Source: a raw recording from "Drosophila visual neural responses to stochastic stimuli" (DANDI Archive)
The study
The authors manipulate ion channel expression in single cell types of the fly motion-detection circuit to ask how the timing of inputs to the direction-selective T4 (light edges) and T5 (dark edges) cells sets speed tuning. T4 receives excitation from Mi1 and Tm3 and inhibition from Mi4 and CT1.

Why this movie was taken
It is one session from a living female Drosophila with RNAi against the calcium channel cacophony in Mi4. T4 and T5 in the optic lobe carry GCaMP6f (brighter when calcium rises; 930 nm excitation). Left: fluorescence, fixed contrast. Right: dF/F against each pixel's 25th percentile in this clip, from -36.6% (black) to +410.8% (white), dim pixels damped. The clip covers 0 to 59.69 s in 195 frames, about 0.31 s apart, each averaging 4 raw frames (raw frames 1-780 of 12762; 13 Hz assumed, although the series header says 3 Hz). Visual stimuli were used in the session, but what was shown in this clip and when is not stored. Stripes or uniform flicker are probably stray stimulus light. Frames appear already motion-corrected, so black margins and jumps can occur; bleaching is uncorrected. 1 px smoothing, enlarged 2x; scale not recorded; orientation may be rotated or mirrored. No structures are labelled.

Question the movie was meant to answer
Does calcium signal in T4 and T5 cells change during the session, and if so where and when?

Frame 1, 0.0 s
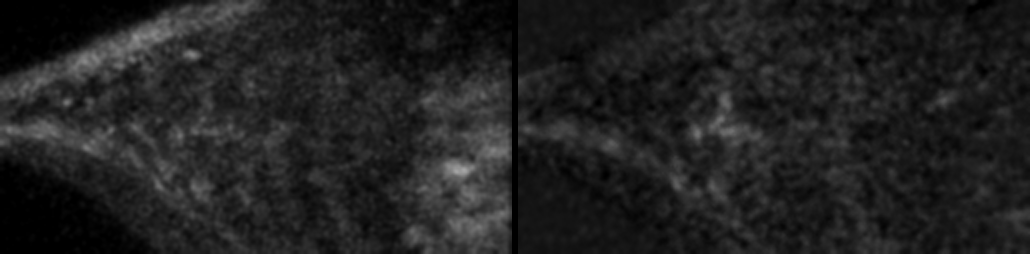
T4 and T5 cells are the first direction-selective neurons in the fly's motion pathway: T4 dendrites in the medulla read moving light edges, T5 dendrites in the lobula read dark ones, and both send axons to four direction-specific layers of the lobula plate. T4 computes direction by combining excitation from Mi1 and Tm3 with inhibition from Mi4 and CT1 that arrives from neighbouring points in space with different timing. Here Mi4 carries RNAi against cacophony, the presynaptic calcium channel that drives transmitter release. The knockdown should therefore weaken or reshape Mi4's inhibition of T4, and the experiment asks whether that shifts speed tuning; T5, which lacks Mi4 input, should be less directly affected.

At the start the T4/T5 population is mostly quiet, and the resting GCaMP6f outlines its anatomy. The bright upper band facing an unlabelled region is probably medulla layer M10 with T4 dendrites, the dimmer lower border layer probably lobula layer Lo1 with T5 dendrites, and the patchy zone of rounded bodies probably the lobula plate cortex, where both types keep their somata (PMC6797552, PMC6338461). Between them would lie chiasm fibres and the lobula plate. Calcium is only modestly raised in a small branched patch inside the wedge and along the lower border.

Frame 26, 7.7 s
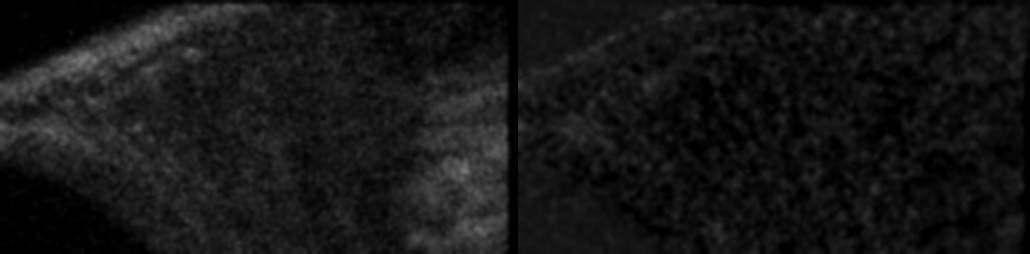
The T4/T5 population settles into a low-calcium state, but part of this early fall is brain movement. The branched patch inside the wedge has already broken into diffuse haze by 0.3 s and is gone by 0.9 s, while the raised signal along the lower border outlasts it and has mostly faded by 2.5 s. From then until 7.7 s no neurite or layer shows a rise that stands out from the flicker. The patch's loss within a second argues against bleaching alone and would fit a brief calcium transient, since GCaMP6f typically decays within a second.

The slower fading from 1.5 to 3 s is different: it dims the whole tissue, including the probable cell bodies, by over a quarter, and those bodies lose their outlines and shift, while the unlabelled regions stay equally dark. The brain has therefore moved slightly in depth and across the field, and it settles back from about 4 s.

Quiet T4/T5 cells are expected when no effective motion drives them. Stray light outside the labelled layers stays at its floor throughout, so the fly is probably viewing a dark, unchanging screen. This stretch cannot tell us whether losing cacophony in Mi4 alters T4 inhibition.

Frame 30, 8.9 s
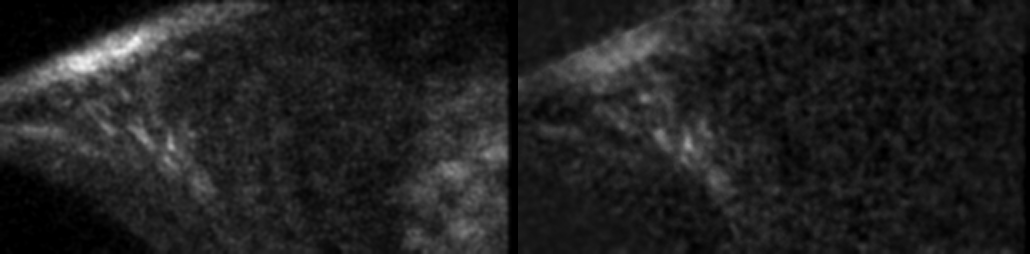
T4/T5 cells now leave their quiet state, with calcium rising in two places within about a second. The upper band, probably the T4 dendrite layer M10, starts first: a patch a little way out from the wedge's tip brightens faintly at 8.3 s, then strengthens and extends farther along the border by 8.9 s. Thin oblique neurites inside the wedge appear weakly at 8.3 s and brighten into a row of streaks and spots by 8.9 s, with the strongest farther from the tip. The patchy zone shows no comparable rise.

T4/T5 arbors are retinotopic, so this staggered recruitment would fit an edge crossing neighbouring receptive fields. The streaks are probably T4 neurites in the chiasm running to or from the active dendrites. Stray light outside the labelled layers begins to creep up in the same second, a first hint that the screen is brightening, which is what T4 cells respond to.

The tissue is still settling back into its earlier position, which sharpens some lower-border streaks, but that explains the band's local, progressive rise poorly. One response does not show how Mi4 knockdown matters.

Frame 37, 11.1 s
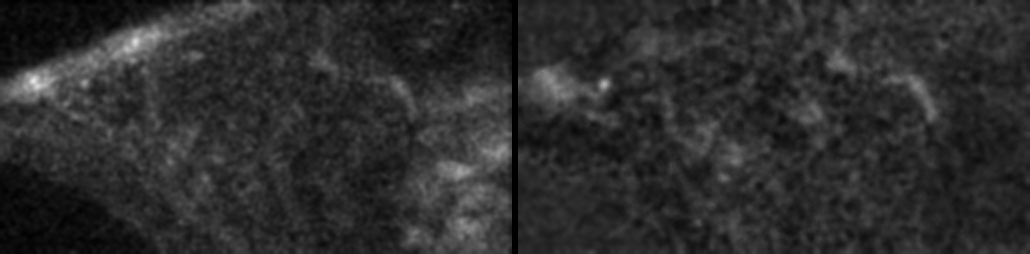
Calcium spreads through the T4/T5 arbors as the visual scene brightens. Stray light outside all labelled tissue climbs steeply from 9.2 to 10.8 s and lifts the whole field evenly, so the general haze in dF/F is screen light, not calcium. On top of it, individual sites take turns. In the upper band the first patch fades while its signal divides, one part moving outward until about 10.2 s, the other moving toward the wedge's tip, which keeps brightening to 11.1 s. The oblique neurites peak near 8.9-9.2 s and have mostly faded by 10.8 s, within reach of GCaMP6f decay.

A small spot beside the tip persists from 10.5 s, a spot deep in the wedge appears at 10.5 s and fades by 11.1 s, and a thin curved process then emerges near the patchy zone, where T4/T5 axons or cell body fibres could run.

A bright edge moving over the eye would recruit retinotopic T4 cells one after another like this. The probable cell bodies hold their place throughout, so a large focus shift is unlikely, although small local movement may affect which thin processes are resolved. Nothing here isolates Mi4.

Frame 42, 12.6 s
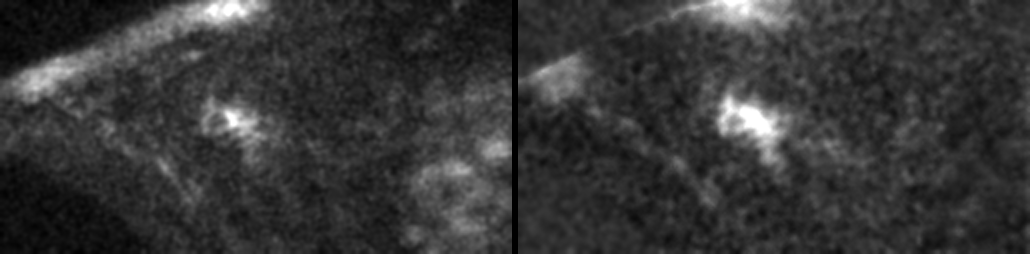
A strong calcium response now enters the lobula plate region, where T4/T5 axon terminals lie. A lobed arbor inside the wedge lights up within one frame at 11.4 s, then its active part moves steadily away from the upper band, passing through clumps, a ring at 12.0 s and a compact, tailed patch by 12.6 s. A smaller patch near the patchy zone also appears at 11.4 s and is weak by 12.3 s. Both can be explained by neighbouring retinotopic terminals being driven in turn, each group dimming within about a second as GCaMP6f allows.

The upper band brightens strongly at its far end from 12.3 s, while the tip stays raised. Band and arbor are therefore active together, as dendrites and terminals of the same T4 population would be.

Stray light climbs further over this second, so the screen is still brightening, the condition that favours T4 over T5. The probable cell bodies hold nearly the same place, which argues against an optical plane sweeping through stationary bright arbors. Small movement may still alter the arbor's outline and the thin rim along the upper border.

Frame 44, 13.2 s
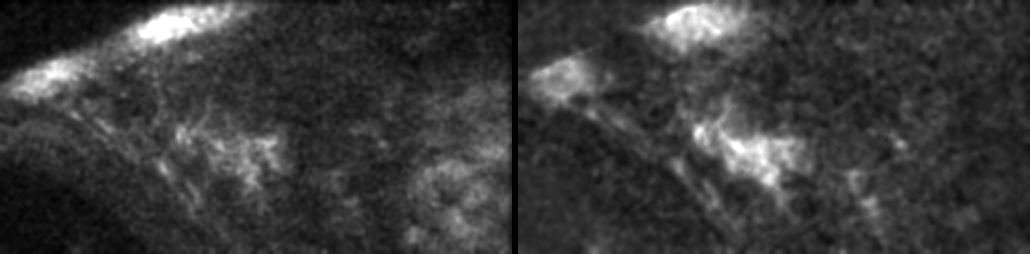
Calcium is travelling through neighbouring T4/T5 arbors, as retinotopic drive from a moving bright edge would produce. In the upper band, the strong rise shifts along the border toward the wedge's tip in two steps, leaving a dimmer trail that fits GCaMP6f decay behind an advancing front. Meanwhile the compact arbor inside the wedge spreads into a wider, branched field, its strongest signal moving toward the lower border as its peak falls. Fine processes resolve at its edge, and weak spots appear deeper, toward the patchy zone.

The brightest lower-border streak and the patchy zone's bodies hold nearly the same positions while these signals move in different directions, so a simple shift of the tissue cannot explain them. Stray light is now near its highest level, so the screen has brightened almost fully. The lower border layer, where T5 dendrites probably lie, stays quiet, as expected if this response is mainly T4's. The knockdown cannot be judged without a comparison fly shown the same stimulus.

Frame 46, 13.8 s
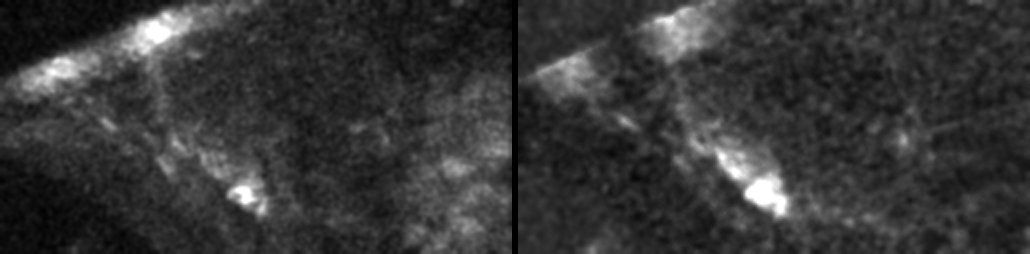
Calcium concentrates farther along the active T4/T5 terminal field while the upper band's response winds down. Within the wedge, the branched field loses its deeper arm and narrows into a strip beside the lower border. Its peak moves along that strip away from the tip, from two small spots at 13.5 s to a compact, much brighter clump by 13.8 s, continuing one steady course through the field. The upper band's main patch still creeps toward the tip but falls clearly by 13.8 s, at a pace GCaMP6f decay could explain.

At 13.5 s a thin process runs from beneath that patch toward the arbor, then blurs. It could be a T4 axon linking dendrites in the band to terminals in the lobula plate, so both sites might belong to the same active cells, but continuity is not proven.

Stray light is flat at its peak while the two sites change in opposite directions, so light level does not drive these changes. The strip may be one direction-specific layer of the lobula plate, with the front crossing its retinotopic map.

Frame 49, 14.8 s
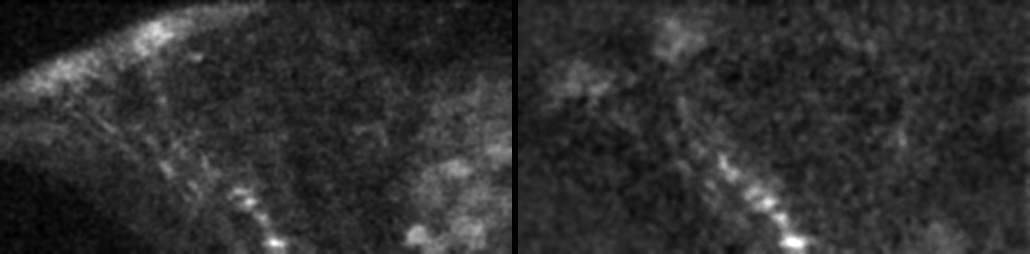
Calcium in the active T4/T5 arbors is now mainly subsiding, with one late site still bright. In the upper band, the patch farther from the wedge's tip falls first, by 14.2 s. The patch nearer the tip holds until then and fades by 14.8 s, the order expected if activity had been moving toward the tip.

Inside the wedge, the saturated clump resolves into a row of beads that dim largely in place, over a time GCaMP6f decay could account for. These beads are probably axon terminal varicosities or fine branches. A further bead, farthest from the tip at the edge of the imaged area, appears at 14.5 s and remains among the brightest at 14.8 s. It completes the outward course of the front, which has crossed the visible strip in about 3 s and reached the limit of view.

Stray light has levelled off slightly below its peak, so the brightening is over as the responses decay. A rounded body at the near edge of the patchy zone begins to brighten from 14.5 s, perhaps the soma of a neuron driven by the same sweep.

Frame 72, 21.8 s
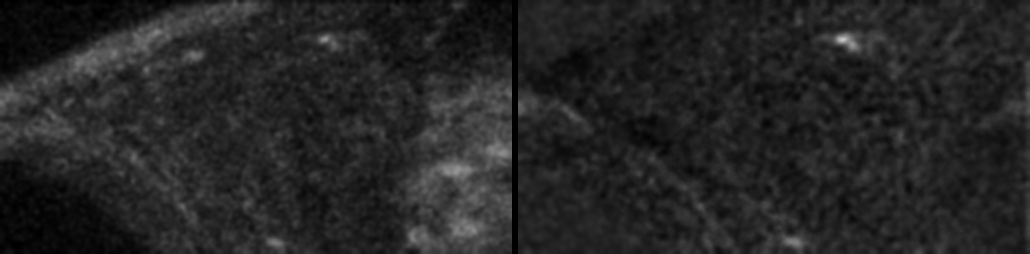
T4/T5 arbors go through a second bout of activity while the screen stays bright, then near baseline as it starts to darken. After both upper-band patches fade by 16.0 s, calcium rises again between their former sites from 16.6 s. It brightens there until about 19 s, hardly moving, and is almost gone by 20.6 s. Stray light is steady over this time, so no moving edge is evident; sustained drive from a bright region, or local motion too small to alter the total light, could explain it.

Inside the wedge the strip's far beads decay over several seconds, slower than a single GCaMP6f transient. By 18.5-19.4 s a line of spots runs from beneath the band patch to the farthest bead, which suggests connected neurites without proving it. The rounded body in the patchy zone more than doubles in signal by 16-17 s and fades by about 20 s. Such slow kinetics suit a soma, so this zone is not silent.

Stray light begins to fall after 20.9 s. As it does, an isolated spot near the upper border brightens sharply at 21.8 s, probably a new response, although focus cannot be excluded for so small a site.

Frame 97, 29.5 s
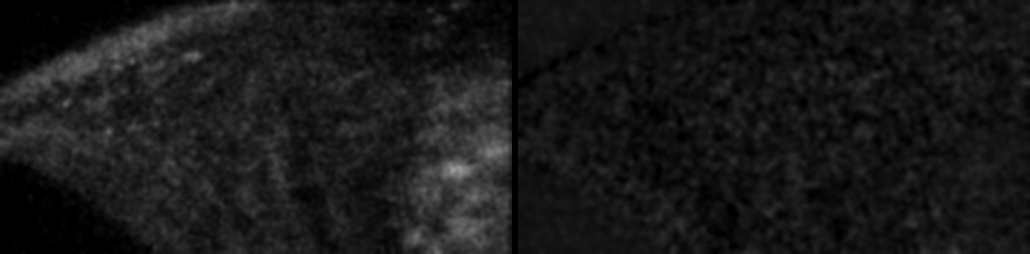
T4/T5 arbors respond to the darkening of the scene, and different input sites take part. Stray light falls through 22-26 s and reaches its floor by 26.8 s. The spot near the upper border stretches into a short process by 23.1 s and fades by 24.3 s. A patch then appears in mid-wedge at 24.0 s, and its signal travels away from the upper band along a beaded strip, reaching the far edge by 26.2 s. This is the same strip and direction as at 11.4-14.5 s.

The lower border layer, silent then, now holds a patch that moves away from the tip from 24.6 to 26.2 s. If this is Lo1, it is where T5 dendrites read dark edges. At 25.2-25.5 s a thin arch joins the patch to fibres inside the wedge, possibly a T5 axon on its way to the strip. T4 and T5 cells tuned to one direction share a lobula plate layer (PMC6338461), which would explain one strip serving both.

The main upper band stays almost quiet; only its tip rises, latest of all, to about 27.4 s. By 28.3-29.5 s the arbors are silent under a dark screen. A dark edge moving over the eye explains this better than refocusing.

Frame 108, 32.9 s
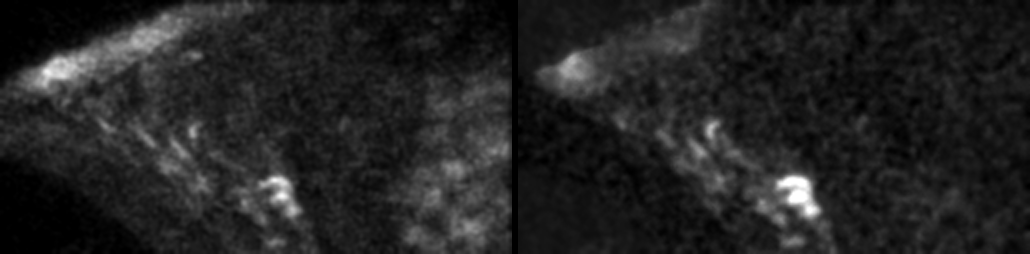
The T4/T5 arbors begin a fourth bout of activity after more than 3 s of near-baseline calcium. During the quiet stretch the screen is dark, and only faint, short-lived streaks and spots show deep in the wedge and near the upper border. The upper band stirs at 32.0 s, and by 32.3 s a thin line beneath it and spots at the far edge of the imaged area join in. This joint onset suggests connected band and line neurites.

By 32.9 s the band's peak has moved toward the wedge's tip, much as it did at 8.9-10.2 s. Inside the wedge the strongest signal travels from the far edge toward the upper band and forms a lobed, saturated clump. That is the reverse of the two earlier sweeps through the lobula plate region, and it runs in a neighbouring strip, slightly deeper. A bright edge moving in the opposite direction would produce this, since each direction has its own lobula plate layer.

Stray light is only starting to rise, so the first responding cells may view the part of the screen where the edge enters. The patchy zone holds its place, so movement plays little part. Mi4's role remains untested.

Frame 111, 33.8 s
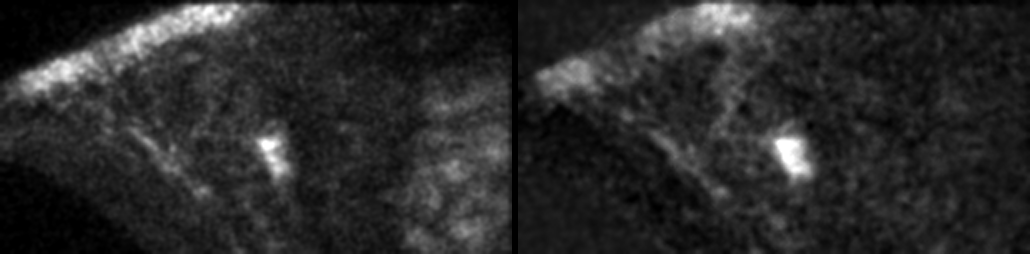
Calcium keeps travelling through neighbouring T4/T5 arbors, now away from the wedge's tip along the outer upper band. The tip patch stays raised, dimming somewhat by 33.8 s, while a second patch appears at 33.2 s and advances outward toward the far end of the visible band. This runs opposite to the 13.2 s bout, as a bright edge moving the other way would require. Four T4 subtypes share M10, so the same band can serve both directions.

Inside the wedge, the saturated clump's lobes nearest the far edge fade as its active region advances toward the upper band, then condenses by 33.5-33.8 s. It moves the opposite way from the 11.4-14.5 s response and lies in a slightly deeper strip, which fits terminals of another direction subtype. At 33.5 s a thin process joins the hooked spot and runs toward the new band patch; by 33.8 s only a diffuse strand remains, so a T4 axon between them is suggested but unproven.

Stray light is rising slowly, so the screen is brightening. The lower-border fibre and patchy zone roughly hold position, so a shift of the tissue cannot account for the movement.

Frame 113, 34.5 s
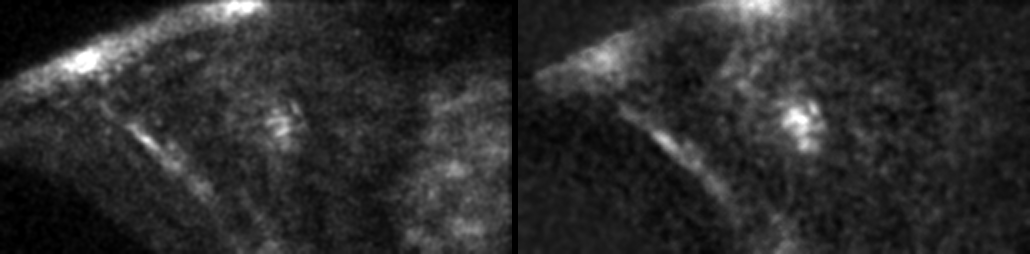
Calcium in the T4/T5 upper band keeps moving away from the wedge's tip, and the patch near the tip now joins in. It leaves the tip as the outer patch reaches the band's visible end. Stray light rises faster over the same frames, so a bright edge is probably sweeping across the screen, and the two patches may be T4 groups of different direction subtypes or different parts of the retinotopic map. A rigid slide of the tissue does not explain it, because the patchy zone holds position.

Inside the wedge, the saturated clump moves on toward the upper band, resolves into beads by 34.2 s and dims by 34.5 s, a pace GCaMP6f decay allows. At 34.2 s fine processes form a branched mesh beneath the outer patch, with a strand reaching toward the clump. The mesh breaks up by 34.5 s, so a dendrite-to-terminal link remains suggestive rather than traced.

The oblique fibre beside the lower border brightens together with the patch leaving the tip, and probably carries calcium signal in neurites serving those dendrites. The nearby lower border layer, the probable site of T5 dendrites, remains quiet during this brightening.

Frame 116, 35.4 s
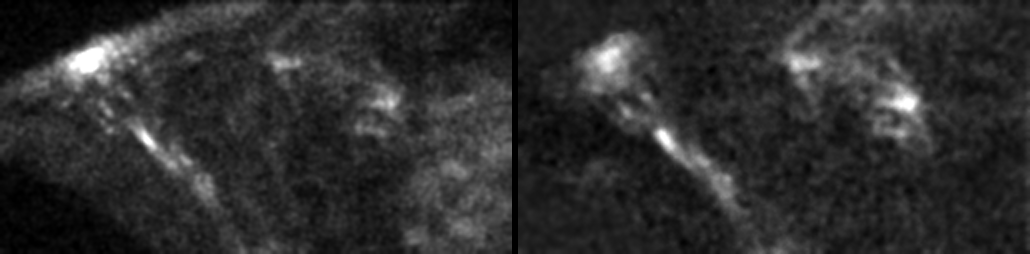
Calcium activity in the T4/T5 arbors passes to neurites nearer the upper border and deeper in the wedge. Inside the wedge, the bright clump shrinks to a few beads at 34.8 s and is nearly gone by 35.1 s, within reach of GCaMP6f decay, as a hooked patch closer to the upper band takes over. It is the next stop on the course the signal has followed from the far edge. Deeper, toward the patchy zone, a second arbor builds from a faint haze at 34.8 s to a bright, two-lobed patch by 35.4 s. A faint arch lies between them, too diffuse to show that they are connected.

In the upper band, the outer patch fades by 35.1 s, whereas the one near the tip slows, stays almost in place and strengthens, together with the oblique fibre below it.

Stray light continues to rise, so a moving bright edge still accounts for stepwise recruitment. The deep arbor's separate position suggests another layer of the lobula plate, perhaps cells tuned to a different direction, but layer identity is not labelled. The patchy zone does not shift, so refocusing is a weak explanation. Mi4's role remains untested.

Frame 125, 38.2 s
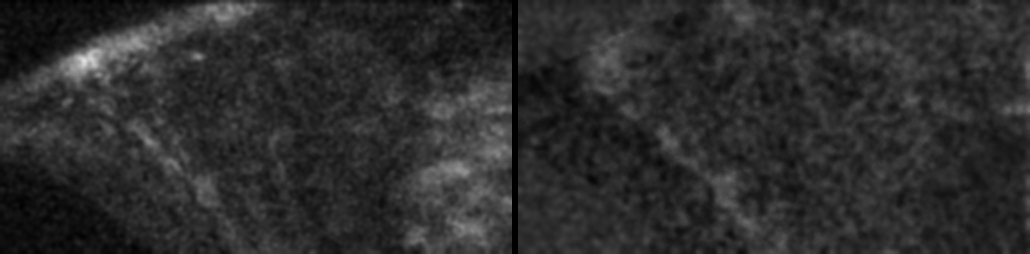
The fourth bout of T4/T5 activity ends as calcium subsides, with sites shutting down in sequence while the screen finishes brightening. The deep arbor goes first: its lower lobe fades by 35.7 s and its main lobe is weak by 36.9 s. The hooked patch holds until 36.3 s, then drops sharply and is lost by 37.2 s. The band patch near the wedge's tip declines slowly, staying raised at 37.5 s and weaker by 38.2 s. GCaMP6f decay could account for the quick losses, but the patch's slow decline probably needs some continuing drive or slower calcium clearance.

A faint arch outlasts the hooked patch, running to the deep arbor's site until 37.5 s. It may be a weakly active neurite bundle.

The oblique fibre beside the lower border fades gradually in place alongside the band patch, so it probably carries the calcium signal of neurites serving those dendrites. Stray light climbs to a steady high level by 38.2 s. It raises dF/F everywhere, even outside labelled tissue, and should not be read as a general calcium increase. The lower border layer, probable home of T5 dendrites, shows no response of its own.

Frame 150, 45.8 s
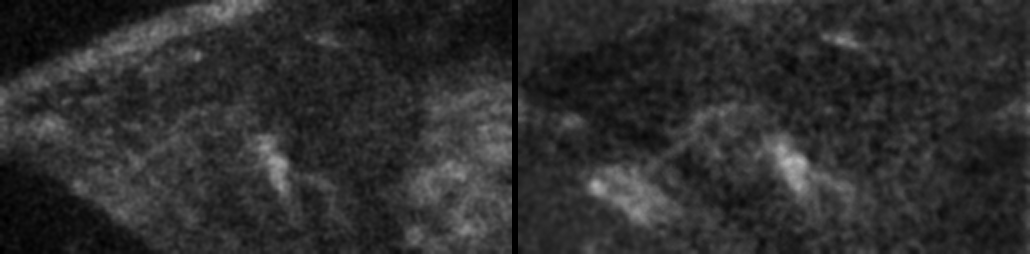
T4/T5 arbors hold one sustained local response under a bright screen, then begin a fifth bout. By 39.4 s the patch near the tip is almost gone and calcium peaks at the upper band's far end, with a faint line running beneath it. This site stays raised for about 5 s while stray light is constant, fading only by 44-45 s, so it probably reflects continued drive from a bright region, not a brief transient. Apart from it, a lower-border streak near the tip and faint spots, the arbors are near baseline at 43.4 s once the stray light is discounted.

The fifth bout recruits different sites. A streak in the wedge at the edge of the imaged area appears by 44.6 s and moves toward the upper border, forming a beaded clump by 45.8 s. From 44.9 s a patch in the lower border layer rises and moves toward the tip, while the main upper band stays near baseline. This pairing of probable T5 dendrites with terminals resembles 25.8 s, but both signals now travel the opposite way. A thin arch from the border patch toward the clump could be a T5 axon.

Stray light has not yet fallen clearly, so a dark edge may be entering a part of the screen that adds little to it.

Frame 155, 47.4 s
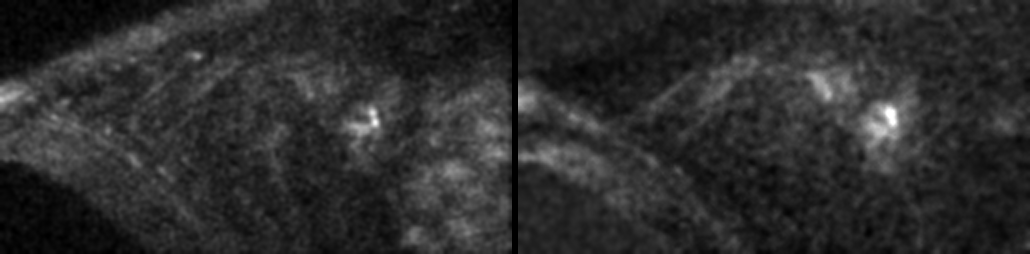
Calcium sweeps through probable T5 dendrites and T4/T5 terminals as the scene darkens. Stray light drops from 46.5 s, and the patch in the lower border layer brightens to a peak near 46.8 s while moving steadily toward the wedge's tip, which it is approaching by 47.4 s. Its fall at the original site is thus the front moving on. Inside the wedge the clump travels toward the upper border at the same time, along nearly the same strip and in the same direction as at 32.3-35.1 s. That earlier sweep came with brightening, so this strip probably holds terminals of T4 and T5 cells that prefer the same direction.

A deeper arbor, first seen at 46.5 s toward the patchy zone, strengthens to saturation by 47.4 s. The arch brightens from 46.2 s and almost meets the clump at 46.8 s, supporting T5 axons that join dendrites to terminals, before dispersing into separate streaks.

The patchy zone stays within a fraction of its resting position until 47.4 s, so a sliding optical plane does not explain the coordinated travel. The main upper band, probably T4 dendrites, remains quiet. Mi4's role remains untested, since T5 lacks Mi4 input.

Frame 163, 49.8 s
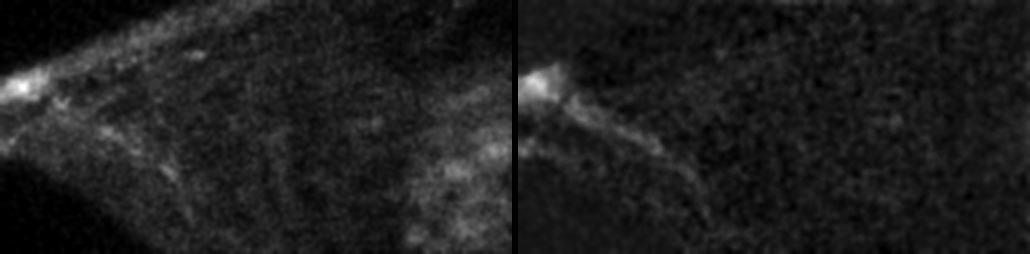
The fifth bout of T4/T5 activity subsides deep in the wedge while signal builds at the tip and along a lower-border fibre. The deep arbor loses its saturated core and the patch nearer the upper border disperses by 47.7 s. An oblique streak and a small mid-wedge patch briefly appear in the same step. The arbor then dims nearly in place, leaving a trace by 49.5-49.8 s, a fade of over a second that suggests residual drive or slow clearance.

Stray light falls almost to its floor by 49.8 s. The lower border layer's front has reached the tip and weakened, while the extreme tip of the upper band strengthens from 48.0 s to 49.8 s and a fibre becomes a continuous raised line leading away from it. This patch lies nearer the limit of view than the one fading at 38.2 s, and another stretch of fibre accompanies it, so the two pairs may be different cells. A late rise at the tip also followed the darkening near 26-27 s. A response of probable T4 dendrites to darkening would be unexpected; T5 neurites could overlap here where the layers converge.

The tissue shifts slightly at 48-49.2 s, which may expose some fibres. Mi4's role remains untested.

